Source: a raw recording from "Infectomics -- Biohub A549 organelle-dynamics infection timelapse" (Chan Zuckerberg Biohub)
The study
Live A549 human lung adenocarcinoma cells are filmed on Mantis, a correlative label-free and light-sheet fluorescence microscope, under three conditions: uninfected (well B2), dengue virus at MOI 5 (B3) and Zika virus at MOI 5 (B4), with 81 fields each.

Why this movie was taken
It is one dengue-well field from a collection made to follow organelle and cell dynamics during infection; it was not chosen for what it shows and may be uneventful. Left panel: fluorescence, green = CAAX-mScarlet (plasma membrane), magenta = H2B-IFP (nucleus). Right panel: label-free phase of the same field, one plane. No channel reports which cells are infected. There are 11 frames, 120 min apart, from 5 h to 25 h after infection (taking the archive's 'hours post perturbation' as the first frame), at 0.260 µm per pixel. The fluorescence is a projection that may not span the cells' whole depth, shown at gamma 0.7 with fixed contrast; the brightest parts can saturate. Bleaching, drift and focus were not corrected. Fields of one well can overlap, so they are not independent replicates.

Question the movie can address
What, if anything, changes in the cells' number, shape, membranes, nuclei and phase texture over these hours, and does it differ from uninfected wells?

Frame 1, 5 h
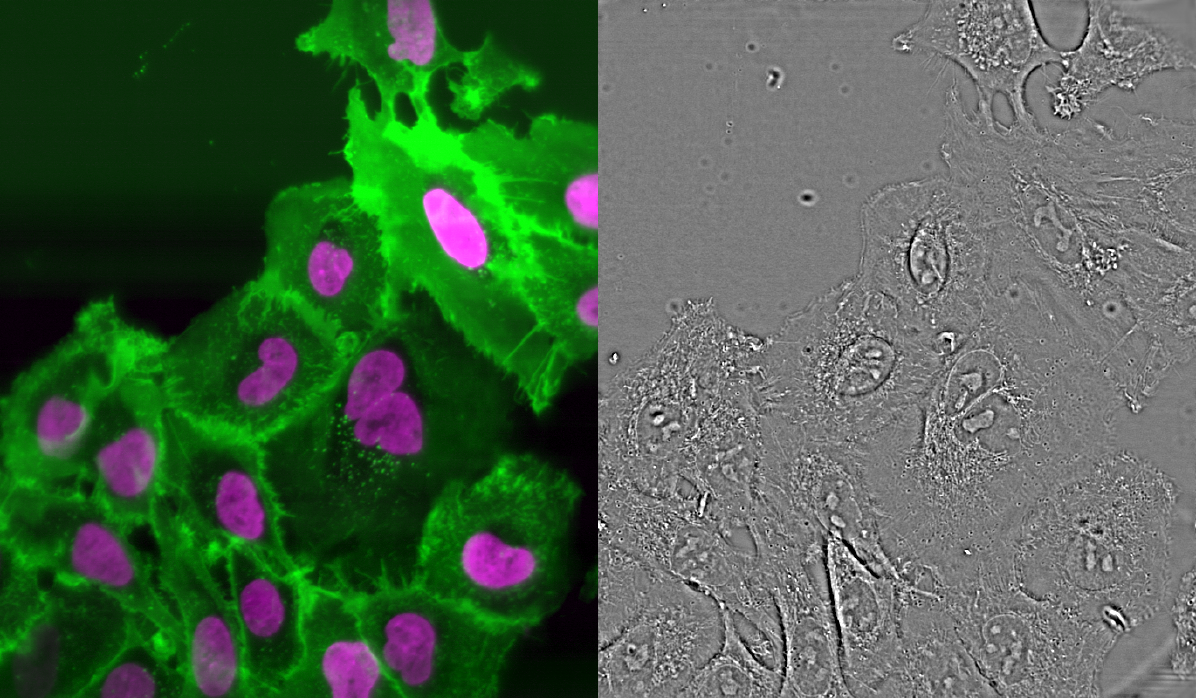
These A549 cells, a lung epithelial tumour line, form a flat, spread sheet with a free edge facing bare substrate. CAAX-mScarlet is anchored by a lipid tail to the inner face of the plasma membrane, so it outlines ruffles, retraction fibres and the fringed, overlapping contacts between neighbours. H2B-IFP marks chromatin, and phase adds nucleoli and granular organelles around the nuclei.

In other work, dengue virus enters by endocytosis, its RNA is translated at the ER, and it replicates in remodelled ER membranes, with new virions usually appearing from about half a day onward. The film asks whether that burden alters cell shape, division or survival. At 5 h, entry and early translation are probably under way in infected cells, but nothing here identifies them.

The cells look healthy and in interphase: nuclei are smooth with diffuse chromatin, nucleoli are distinct, and no mitotic figures or clearly fragmented nuclei appear. One very broad, thin cell holds two pressed-together nuclei, or one deeply lobed nucleus, probably from failed cytokinesis, which is common in tumour lines. CAAX puncta cluster beside it, over granular cytoplasm in phase, probably endosomes or lysosomes carrying internalised membrane. The much brighter cell above probably just expresses more of both reporters. None of these features can be credited to virus without the uninfected well.

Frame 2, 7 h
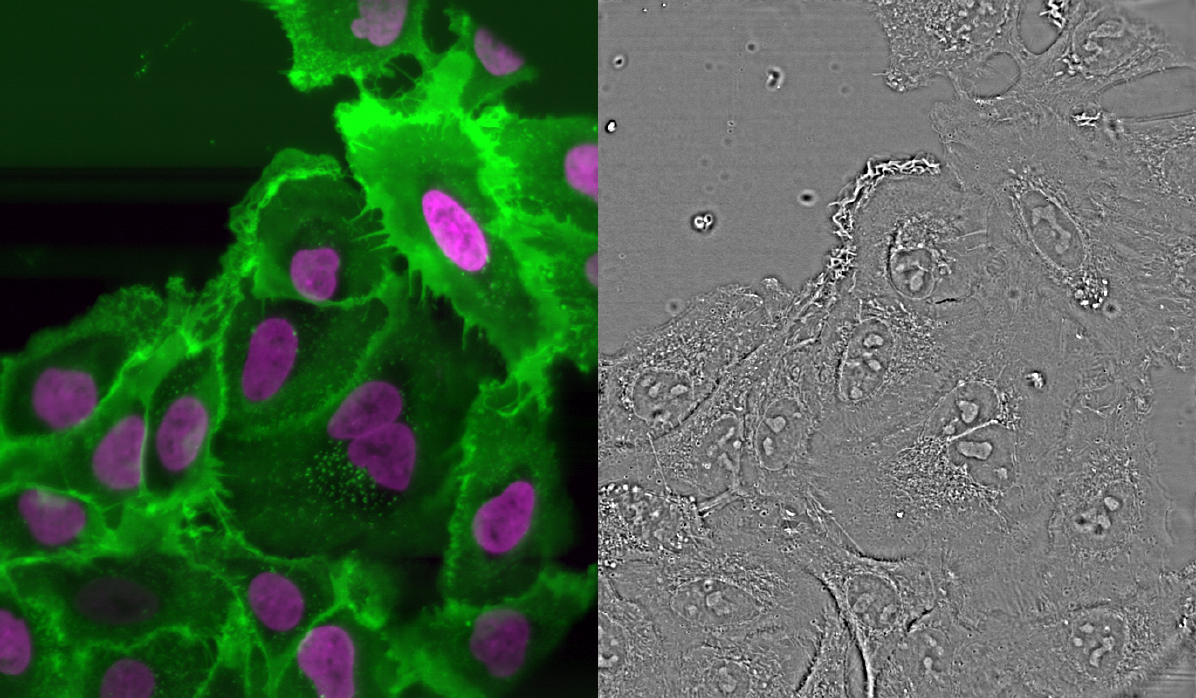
The sheet's free border is actively remodelling, with cells crawling and changing neighbours. The cell beside the very bright one has pushed several micrometres into the open space, and its smooth margin is now a thick band of ruffles. CAAX is strong there and phase shows crumpled folds, so stacked membrane probably accounts for the signal. Actin polymerisation, probably driven by Rac, likely extends the lamellipodium, and poorly attached parts lift and fold back. Behind it, a kidney-shaped nucleus has become a smooth oval, probably as cytoskeletal forces on it changed. Cells further left have shifted enough that two-hour sampling leaves some identities uncertain.

The broad cell keeps its paired nuclei, and phase now shows a line between them, which favours two nuclei over one lobed nucleus. Its CAAX puncta also persist, so this is a stable state.

No mitosis or death is visible. Ruffling is common in uninfected A549 cells, so it does not indicate dengue.

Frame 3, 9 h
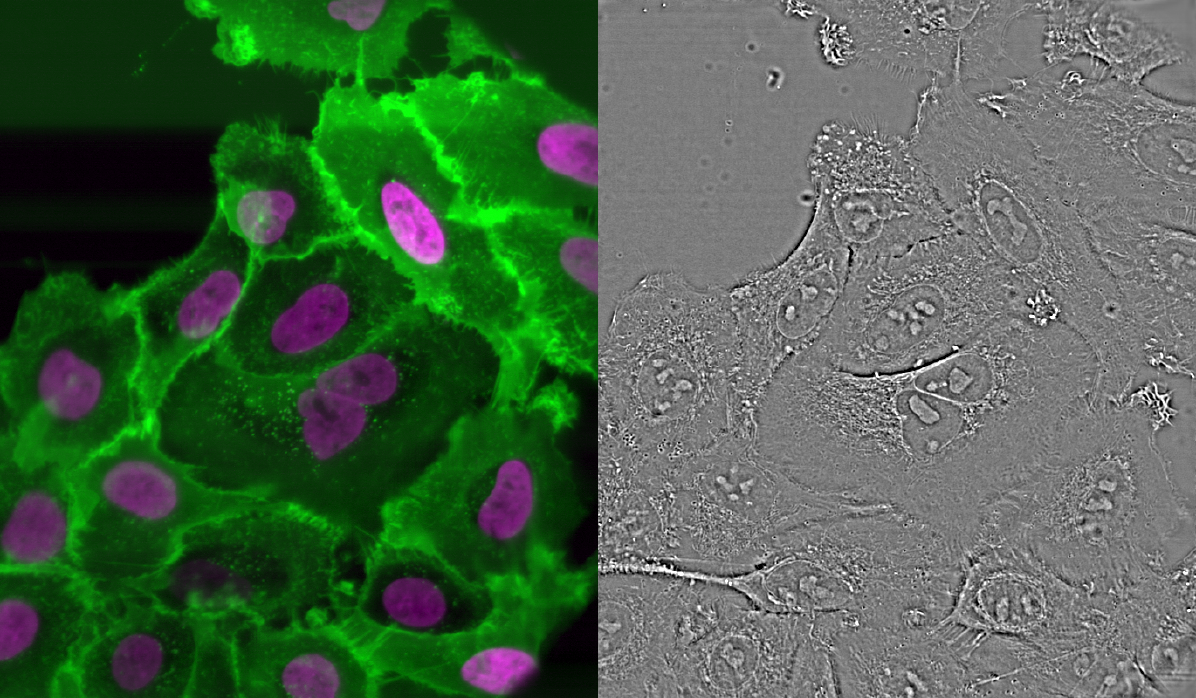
The free border has changed how it moves: the edge cell's thick ruffle band is gone, leaving a thinner, granular margin with fine CAAX-positive spikes. The folded membrane was probably resorbed or flattened as actin protrusion eased; the spikes could be filopodia or retraction fibres. Next to this cell, a neighbour now borders the open space with a smooth, concave edge, which suggests contractile actin tension rather than protrusion.

Behind the edge, the cell with the oval nucleus has shifted and turned against the paired-nuclei cell, and phase shows a sharp line at their contact, probably a thickened or overlapping border. The paired nuclei stay separate, while their CAAX puncta and granular cytoplasm now lie beside rather than below them, so the organelles moved together. Lower down, the cell with faint H2B appears to have crawled inward, trailing a long, thin process.

No mitosis or death is visible, and this motility alone does not indicate dengue.

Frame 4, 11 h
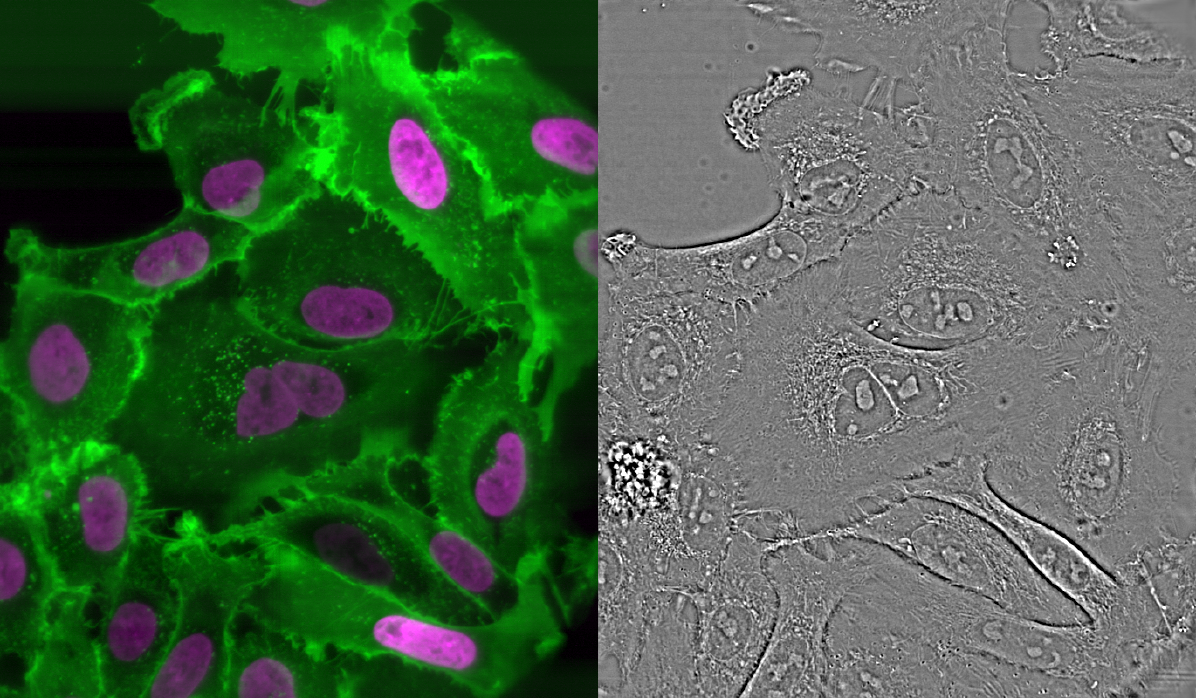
The free border has switched back to protrusion. The edge cell has advanced and again carries a thick CAAX-rich band with crumpled phase folds, so ruffling here comes and goes, probably with bursts of Rac-driven actin assembly. Its neighbour has stretched along the gap and its nucleus has turned with it, while its edge stays smooth and concave, consistent with a tensed actin cable.

Inside the sheet, the paired nuclei have shifted and rotated together, still divided by the phase line and flanked by their CAAX puncta. The oval-nucleus cell now has fine CAAX strands on one side, probably retraction fibres. Lower down, the faint-H2B cell has crawled fast: its nucleus lies about 38 µm from where it was two hours ago, and beside it a neighbour has narrowed into a thick-edged spindle.

A dense, coarse clump of vesicles has appeared in phase at the left. It holds an H2B-positive speck far smaller than a nucleus, so it is probably cell debris, perhaps with a scrap of chromatin from a cell that died out of view. No mitosis or clear death is visible among the spread cells, and nothing points specifically to dengue.

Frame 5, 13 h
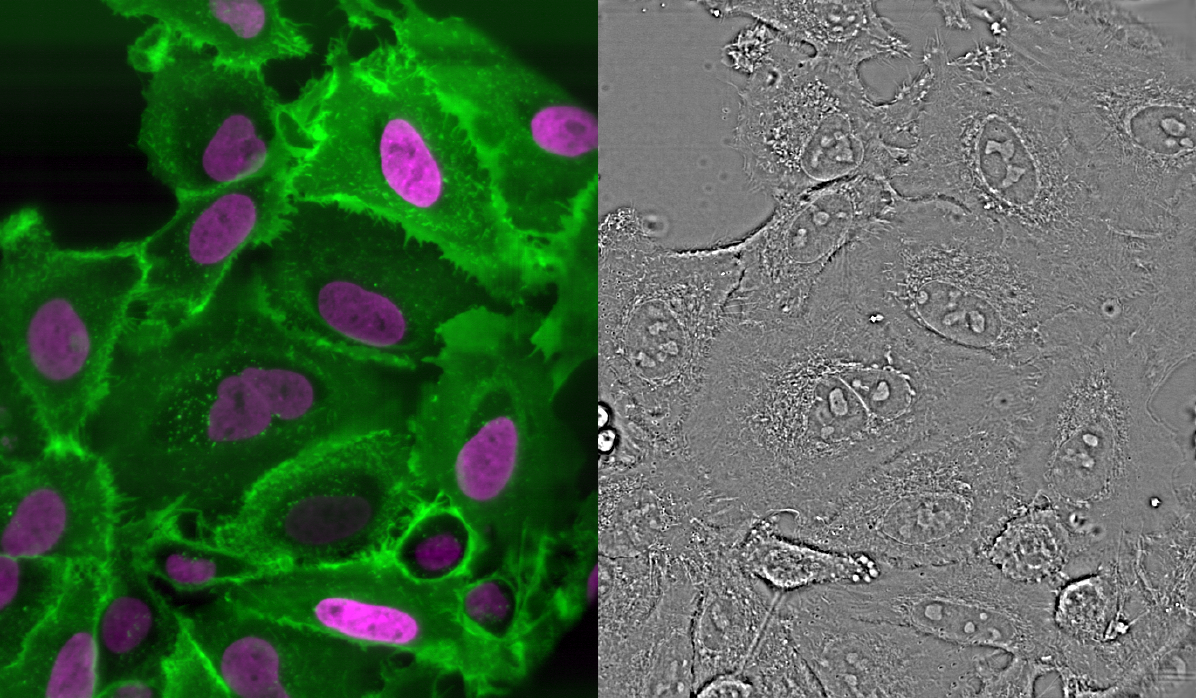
The spindle cell has probably divided. In its place lie two small, rounded cells with compact nuclei, each about 100 µm² and less than half the size of a typical neighbour's, without a visible metaphase or anaphase figure. Two hours is long enough for an unseen mitosis, and early-G1 daughters stay thick, with CAAX concentrated around their rims, until adhesions rebuild. Shrinkage before death is possible, but neither nucleus is fragmented; respreading would favour division. A third small, thick cell has appeared further left. Phase shows a fine strand running from it towards another rounded cell, perhaps a cytokinetic bridge or a retraction fibre.

Around them, the faint-H2B cell has lost its elongated shape and spread into a fringed oval. Another neighbour of the new pair, whose nucleus was indented two hours ago, has extended a broad lamella as that nucleus became oval. At the gap, the edge cell's ruffle has shrunk and its neighbour has withdrawn inward, towards the sheet. Of the dense clump, only refractile vesicles remain in view at the field's margin, with H2B-positive specks beside them, which fits loose debris being carried along.

Division would show that some cells still cycle, but not whether they are infected.

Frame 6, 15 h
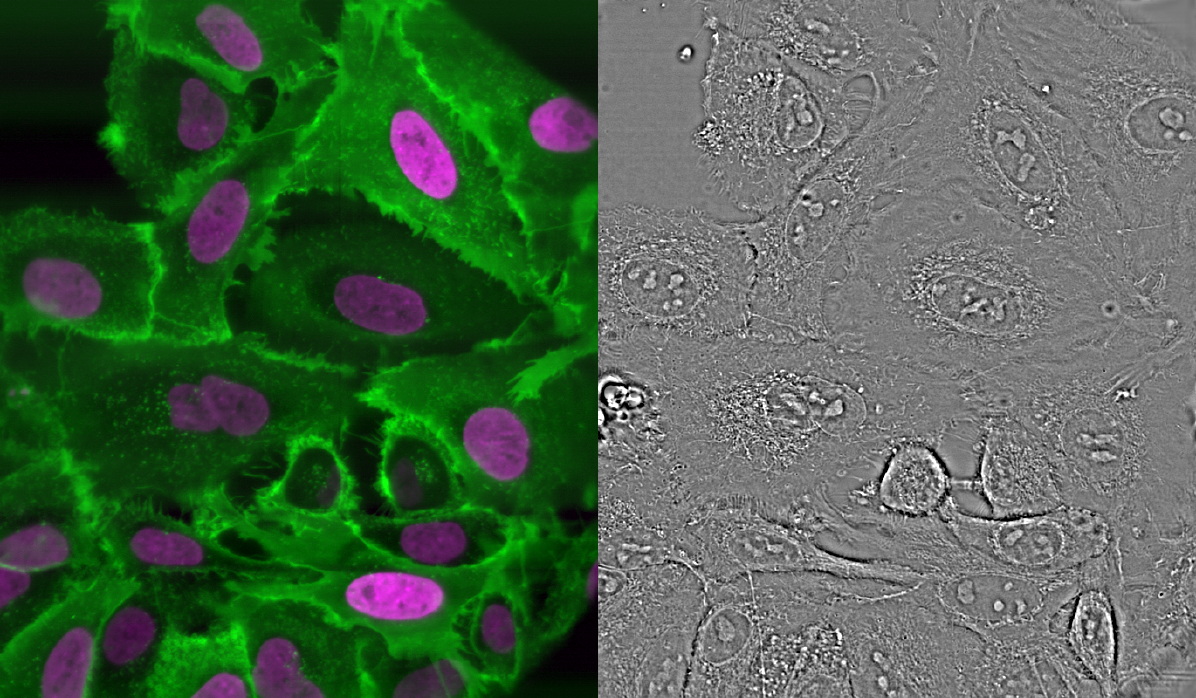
The faint-H2B cell has divided. Where its fringed oval lay, two small, thick cells now face each other, both with the same unusually faint H2B, and phase shows a short bridge joining them, probably the intercellular bridge left by cytokinesis. The daughters mirror each other: their nuclei sit on the sides facing the bridge, with CAAX puncta clustered on the far sides, probably endosomes or Golgi gathered around the centrosomes. Dense CAAX fringes and fine strands suggest they are already re-attaching.

The earlier small pair now looks more like daughters than dying cells. One has flattened, with a larger nucleus and distinct nucleoli; its presumed sister remains narrow and thick, so respreading is uneven. The third small cell has also spread.

At the gap, cells on both sides have advanced, and the smooth concave edge has given way to fringed margins. The paired nuclei overlap more, and their dividing line is no longer clear in phase.

Cell cycling therefore continues at 15 h, but the dividing cells' infection status is unknown.

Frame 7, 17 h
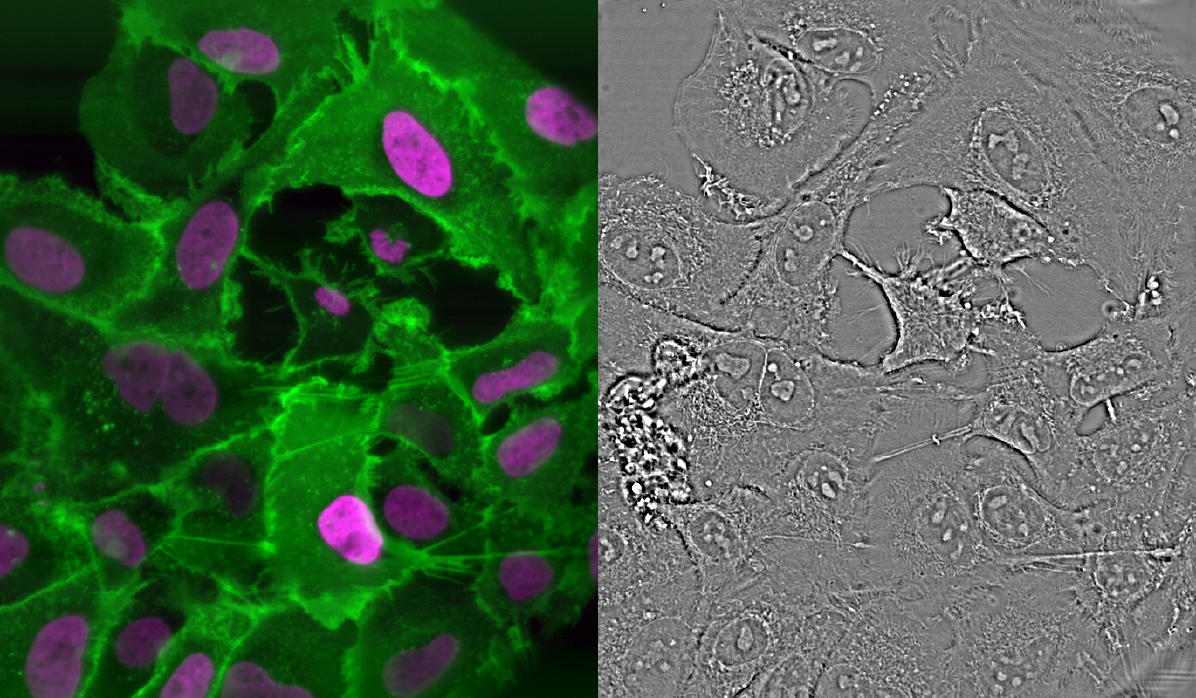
The oval-nucleus cell, broad and flat at the sheet's centre, has divided. Two small daughters occupy its place, with compact, irregular nuclei of about 70 to 80 µm², against about 320 µm² in the mother, that fit chromatin still decompacting after telophase. Rounding for mitosis pulled the mother's margins inward, so bare gaps now surround the pair. Fine CAAX spikes span parts of these gaps, probably retraction fibres that help guide respreading. The neighbour whose nucleus had turned from indented to oval has also divided: two already flattened cells, with nuclei of about 200 µm² each, flank a small hole crossed by a short phase-bright bar, probably their intercellular bridge.

The faint-H2B daughters are respreading quickly. Both have flattened and their nuclei have enlarged, while the strongly H2B-positive cell has turned and pushed between them. A straight CAAX strand runs between the sisters across that cell and carries a dense knot near its middle in phase, so it is probably their stretched bridge with its midbody.

The paired nuclei again show separate outlines in phase, supporting a binucleate cell. Over it, the clump has grown into a mass of vesicles containing a few H2B-positive specks, so remains of a dead cell are likely. Division still gives no evidence of infection status.

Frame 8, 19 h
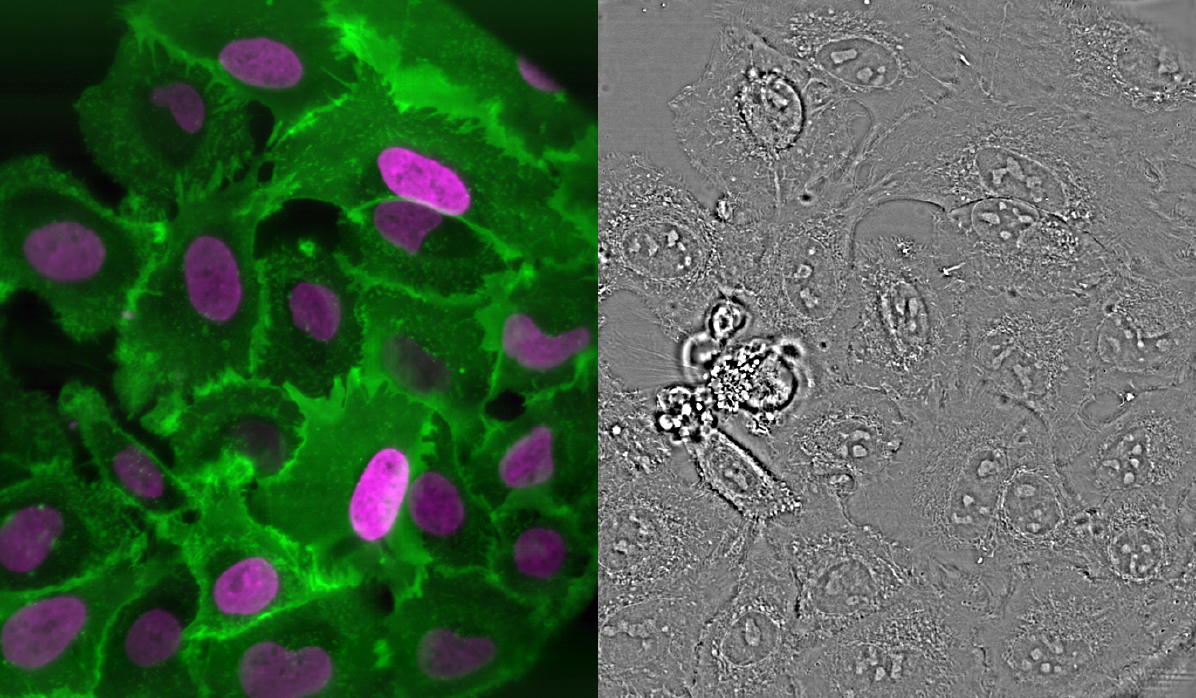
The binucleate cell has lost its spread territory. Neither of its nuclei remains visible, bare substrate has opened beside its former position, and fine strands, probably retraction fibres, cross that space. On the very spot where the nuclei lay, phase shows a rounded, highly refractile body with vesicles and bleb-like spheres. This is probably the same cell rounding up and dying, although the H2B channel shows only faint specks there, no nucleus. The body may sit above the fluorescence projection, so mitotic rounding under the old debris, or detachment with debris left behind, remains possible. A neighbour below has moved into the vacated area as a thick-edged, elongated cell.

The oval-nucleus cell's daughters have respread quickly. Their nuclei have more than doubled in projected area, phase shows nucleoli again, and their fringes now meet neighbours, closing most of the gaps left by rounding. One has settled with its nucleus against that of the very bright cell. This supports a completed division.

The strongly H2B-positive cell has spread further between the faint-H2B sisters, and the strand between them is gone, consistent with abscission or retraction. One possible death in a dengue well cannot be attributed to virus.

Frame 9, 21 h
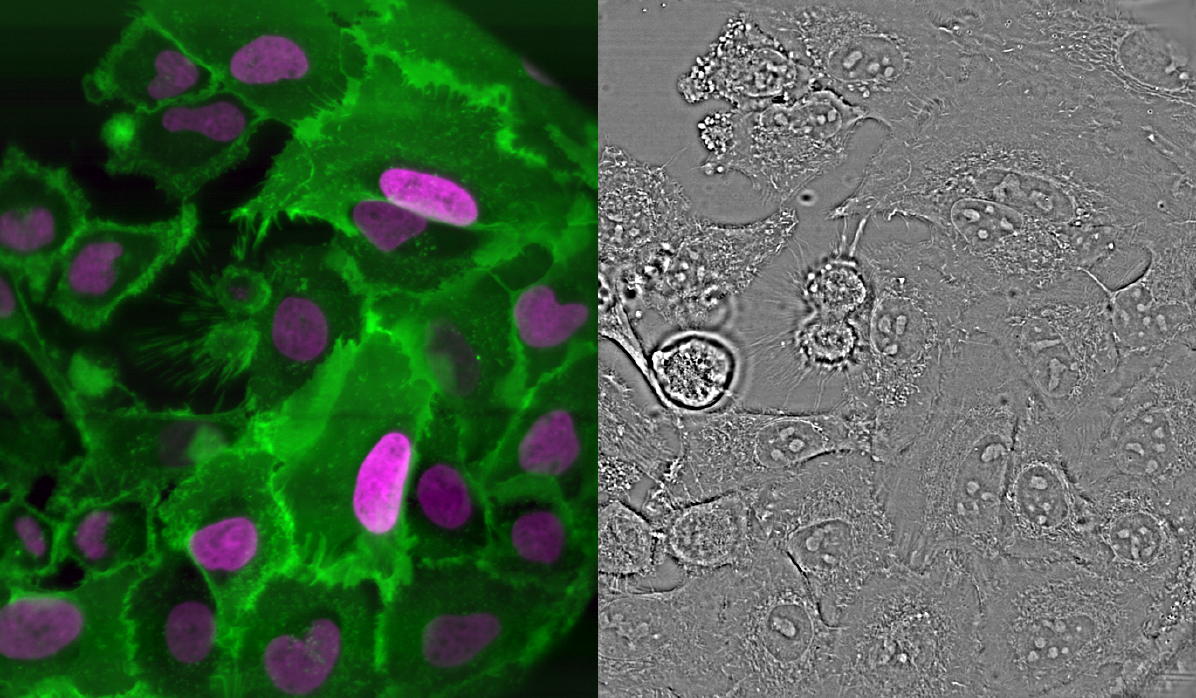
Several cells have divided in this interval. The edge cell's neighbour, which earlier bordered the gap with a smooth concave edge, has been replaced by two small, thick cells joined side by side in phase, consistent with late cytokinesis or recent daughters. Long CAAX-positive retraction fibres fan over the substrate it vacated, probably still anchored at its old integrin adhesions, where they can guide respreading.

The edge cell has probably divided too. Two cells share its place, already flat with nucleoli and separated by a CAAX-rich border, while clustered blebs line their outer margins, common during post-mitotic respreading. To the left and lower left, two single nuclei of about 300 and 240 µm² have each given way to a smaller pair, probably two further divisions.

A smooth, refractile sphere about 20 µm across has appeared near the earlier vesicular body. It could be the dying binucleate cell or the missing elongated neighbour. It shows no H2B, whereas mitotic spheres elsewhere in this experiment show a bright chromosome plate, so death or detachment is likelier than mitosis. That is not decisive, because one of the thick new daughters shows almost no H2B either.

Proliferation clearly continues at 21 h, in cells of unknown infection status.

